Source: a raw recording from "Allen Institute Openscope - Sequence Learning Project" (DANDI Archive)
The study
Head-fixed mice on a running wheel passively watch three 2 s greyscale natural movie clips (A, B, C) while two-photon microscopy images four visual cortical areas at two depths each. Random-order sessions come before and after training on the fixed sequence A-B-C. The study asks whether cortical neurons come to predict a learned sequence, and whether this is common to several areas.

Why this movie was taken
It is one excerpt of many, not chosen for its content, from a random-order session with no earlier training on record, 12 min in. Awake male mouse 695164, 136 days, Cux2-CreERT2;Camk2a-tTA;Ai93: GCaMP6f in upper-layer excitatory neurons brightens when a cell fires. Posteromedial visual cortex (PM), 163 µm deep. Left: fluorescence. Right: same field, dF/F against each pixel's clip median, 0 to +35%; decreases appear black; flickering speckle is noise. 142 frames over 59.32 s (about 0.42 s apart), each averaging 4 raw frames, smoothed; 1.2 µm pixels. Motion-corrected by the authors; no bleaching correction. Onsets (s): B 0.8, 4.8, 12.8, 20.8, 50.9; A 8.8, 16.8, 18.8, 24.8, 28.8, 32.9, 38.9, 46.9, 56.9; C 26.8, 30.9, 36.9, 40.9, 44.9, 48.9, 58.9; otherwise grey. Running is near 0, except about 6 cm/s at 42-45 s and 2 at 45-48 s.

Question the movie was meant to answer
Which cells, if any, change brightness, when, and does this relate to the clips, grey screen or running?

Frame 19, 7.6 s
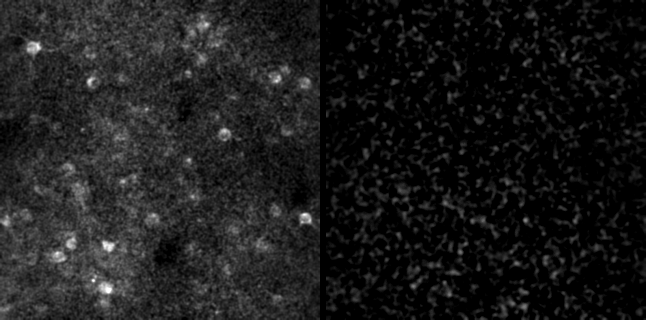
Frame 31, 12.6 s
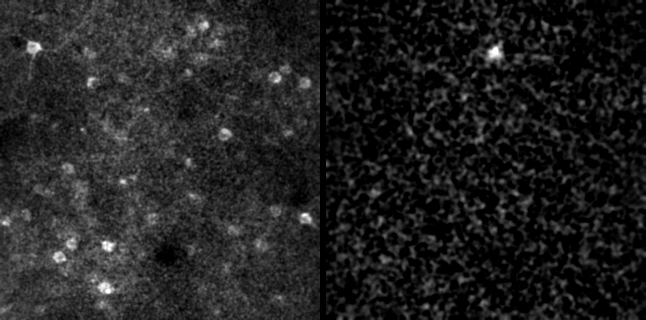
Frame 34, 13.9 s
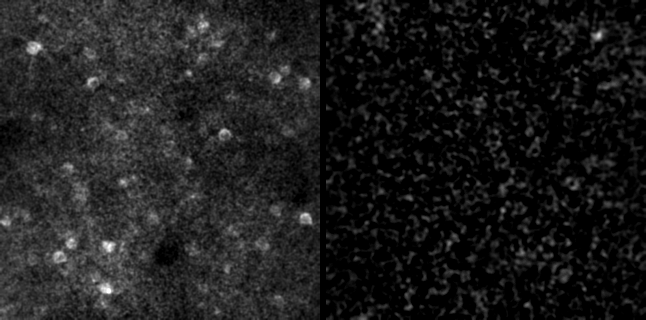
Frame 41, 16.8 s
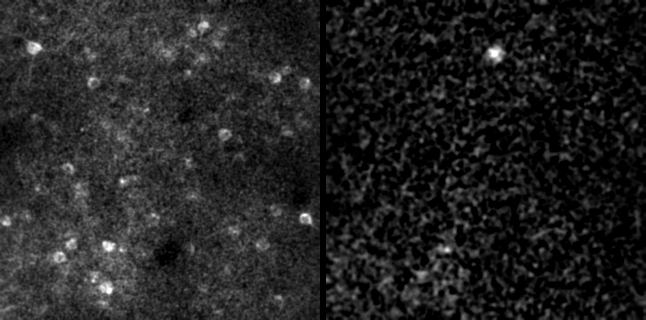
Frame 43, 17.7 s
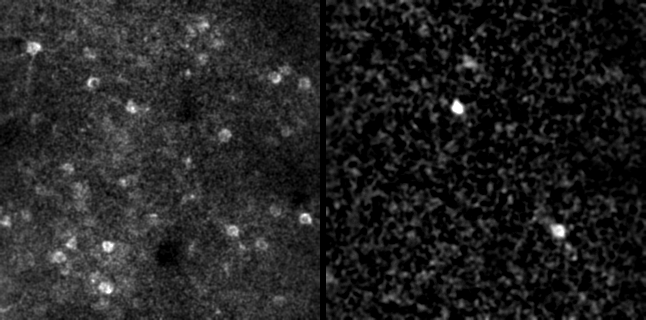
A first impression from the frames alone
A pyramidal cell that prefers grey, rising with a delay and falling silent once any clip begins. Frames and notes: this soma rises on every grey screen from 2.8 s on (clear at 12.6, 16.8, 23.6 and 37.0 s, faint near 8.8 s) and shows no separate rise in A, B or C, whether the mouse is still or running. The rise comes 0.4-2 s after grey onset, too late and too variable for a simple offset response. Inference: clip-driven inhibition may be lifted on grey, the cell may prefer a uniform field, or activity may build toward the next clip. Established: cells suppressed by contrast are known in visual cortex, so the cell type may not be new; the slow, variable delay is the less explained part.

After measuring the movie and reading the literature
One brain cell answers mainly the grey screen
One nerve cell in a mouse's higher visual cortex lit up for all nine blank grey screens and for at most one of twenty film clips, and what is very probably the same cell again preferred the change to grey three days later.

Three tests needed for a mechanism could not be run: varying contrast or luminance, eye and pupil records, and the full session. The claim is therefore about what one cell does, not why.

The pixels bear out the first reader's main observation. Subtracting the mean clip image from the mean grey image leaves one dominant soma with fanning dendrites in posteromedial cortex. It rose for 9 of 9 grey screens (4.6-24.7%), all above every one of 20 clips (-3.1 to +4.4%; p = 5e-6, about 4e-4 after correction for 85 regions). With other windows and radii 6-9 of 9 greys exceed every clip. Motion, whole-field brightness and neighbours do not explain it. Averaging blurs time by about 0.4 s but cannot tie the signal to grey.

Two points go against the reader. First, the cell is not strictly silent in clips: a bump at 26.9-27.8 s in one clip C reaches 8.5%, against at most 1.3% elsewhere in clips. Second, the 8.8 s signal peaks inside clip A, as the late end of the weakest grey response, and decay after clip onset takes 0.5-1 s. Only one grey included running.

The delay varies from 0.3 to 2.2 s. That spread is beyond noise in the main movie (p<0.0002), marginally so on day 139 (p = 0.047).

The same plane was filmed three days later, after 500 repeats of the training sequence. At the registered position a cell again preferred grey: 9 clip-to-grey slots gave 1.3-14.7% against a clip maximum of 1.3%, so the weakest grey practically ties the highest clip (AUC 0.95 over all 12 greys, p = 5e-6). The dendritic pattern matches at nearly the same offset (r 0.37; best distant offset 0.25). I infer the same neuron. Second and third consecutive greys there gave only 0.6, 2.0 and -0.5% (n = 3), which argues against tonic grey preference and against anticipation; the one double grey in the main movie points the other way, with a larger second burst.

In four other fields, one AM cell also preferred grey but peaked at 0.6-0.8 s; LM and another PM field had none at p<0.001, and V1 had too few greys.

The best description is a stimulus-off excitatory cell. Inhibition by clips, lack of drive, luminance and eye signals remain untested. The kind is known: PMC12094227 reports STIM-OFF cells across mouse visual cortex, including a ramping type that inactivates at stimulus onset, and PMC10849505 reports grey-ramping layer 2/3 cells before training. What is left is one clean PM case with 2 s movies, seen in two sessions, with an unexplained variable delay. A link between delay and preceding clip duration did not repeat. The record reports no cell responses.

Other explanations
1. Tonic uniform-field preference / suppressed by contrast (about 40%, overlaps the main account). For: clips end it; second burst at 54.9-56.9 s. Against: fades in long greys of day 139. Needed test, contrast variation: cannot be run.
2. Off or rebound response to clip offset (about 45%, overlaps). For: seen after A, B and C; fading on day 139. Against: delays up to 2.2 s and spread beyond noise; the second burst in the double grey had no clip offset before it. An AM cell peaked at 0.6-0.8 s, so sampling allows a faster rise.
3. Build-up to the next clip (about 8%). For: main-movie mean still rising at 2 s. Against: on day 139 the mean peaks at 1.0 s and falls within grey; the third grey before a clip is silent; order is random.
4. Luminance change: clip and grey luminance not given; cannot be tested.
5. Pupil, eye movement or arousal locked to grey (about 10%): no eye data.
6. Neuropil, focus, motion, screen light (under 2%): checks.
7. Chance pick from 85 ROIs (under 1%): corrected p about 4e-4; repeated on day 139.
8. Processing: 4-frame averaging and smoothing blur time by about 0.4 s and can soften the rise, but cannot time it to grey or spread delays over 0.3-2.2 s. dF/F against the clip median hides decreases in the right panel; I used the left panel. The excerpt (1 min of about 70) limits generality, not this contrast.

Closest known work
Nearest: PMC12094227 (opened). Allen Neuropixels, 28,926 visual cortex cells. Clusters 4 and 5 ('STIM-OFF', including pyramidal cells) are suppressed during images and active in grey and omissions; cluster 4 is step-like, cluster 5 ramps through grey, peaks at stimulus onset, then rapidly inactivates, without image specificity. Same: clip-independent near-silence, slow rise in grey, fast fall. Differs: 250 ms images in a trained task; here 2 s movies, passive, random order, calcium, one PM cell in two sessions 3 days apart. Left as new: this case and its variable delay.
PMC10849505 (opened): two-photon L2/3 V1; cells active about 300 ms after grey onset and cells ramping to the end of an 800 ms grey, present before training. Gratings; individual cells not tracked.
PMC8397766 (opened): tracked V1 cells over weeks; passages read do not describe grey-preferring cells.
PMC11933010 (opened): superior colliculus movie clusters; passages read do not describe this response.
PMC6948932 and PMC3184003 were leads but not in the open collection.

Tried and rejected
Delay shorter after longer clip runs: main threshold delays 1.17, 2.18, 1.52, 1.28 s after 2 s of clips vs 0.79, 0.39, 0.32, 0.76 s after 6-10 s, but half-peak delay rho -0.61, p 0.11, and day 139 rho 0.13, p 0.74; confounded with time in the clip. Rejected.
Amplitude vs run length: no relation (p 0.86, 0.39).
Field-wide grey preference: the other ROIs with p<0.002 correlate with this soma and lie on or near its processes.
V1 grey cells: p 0.001-0.01 among 48 ROIs with 5 greys, two adjacent at the end; not counted.
Strict 'never in clips': rejected, one bump in C.
Not runnable: full-session alignment, pupil and eye position, contrast or luminance variation.

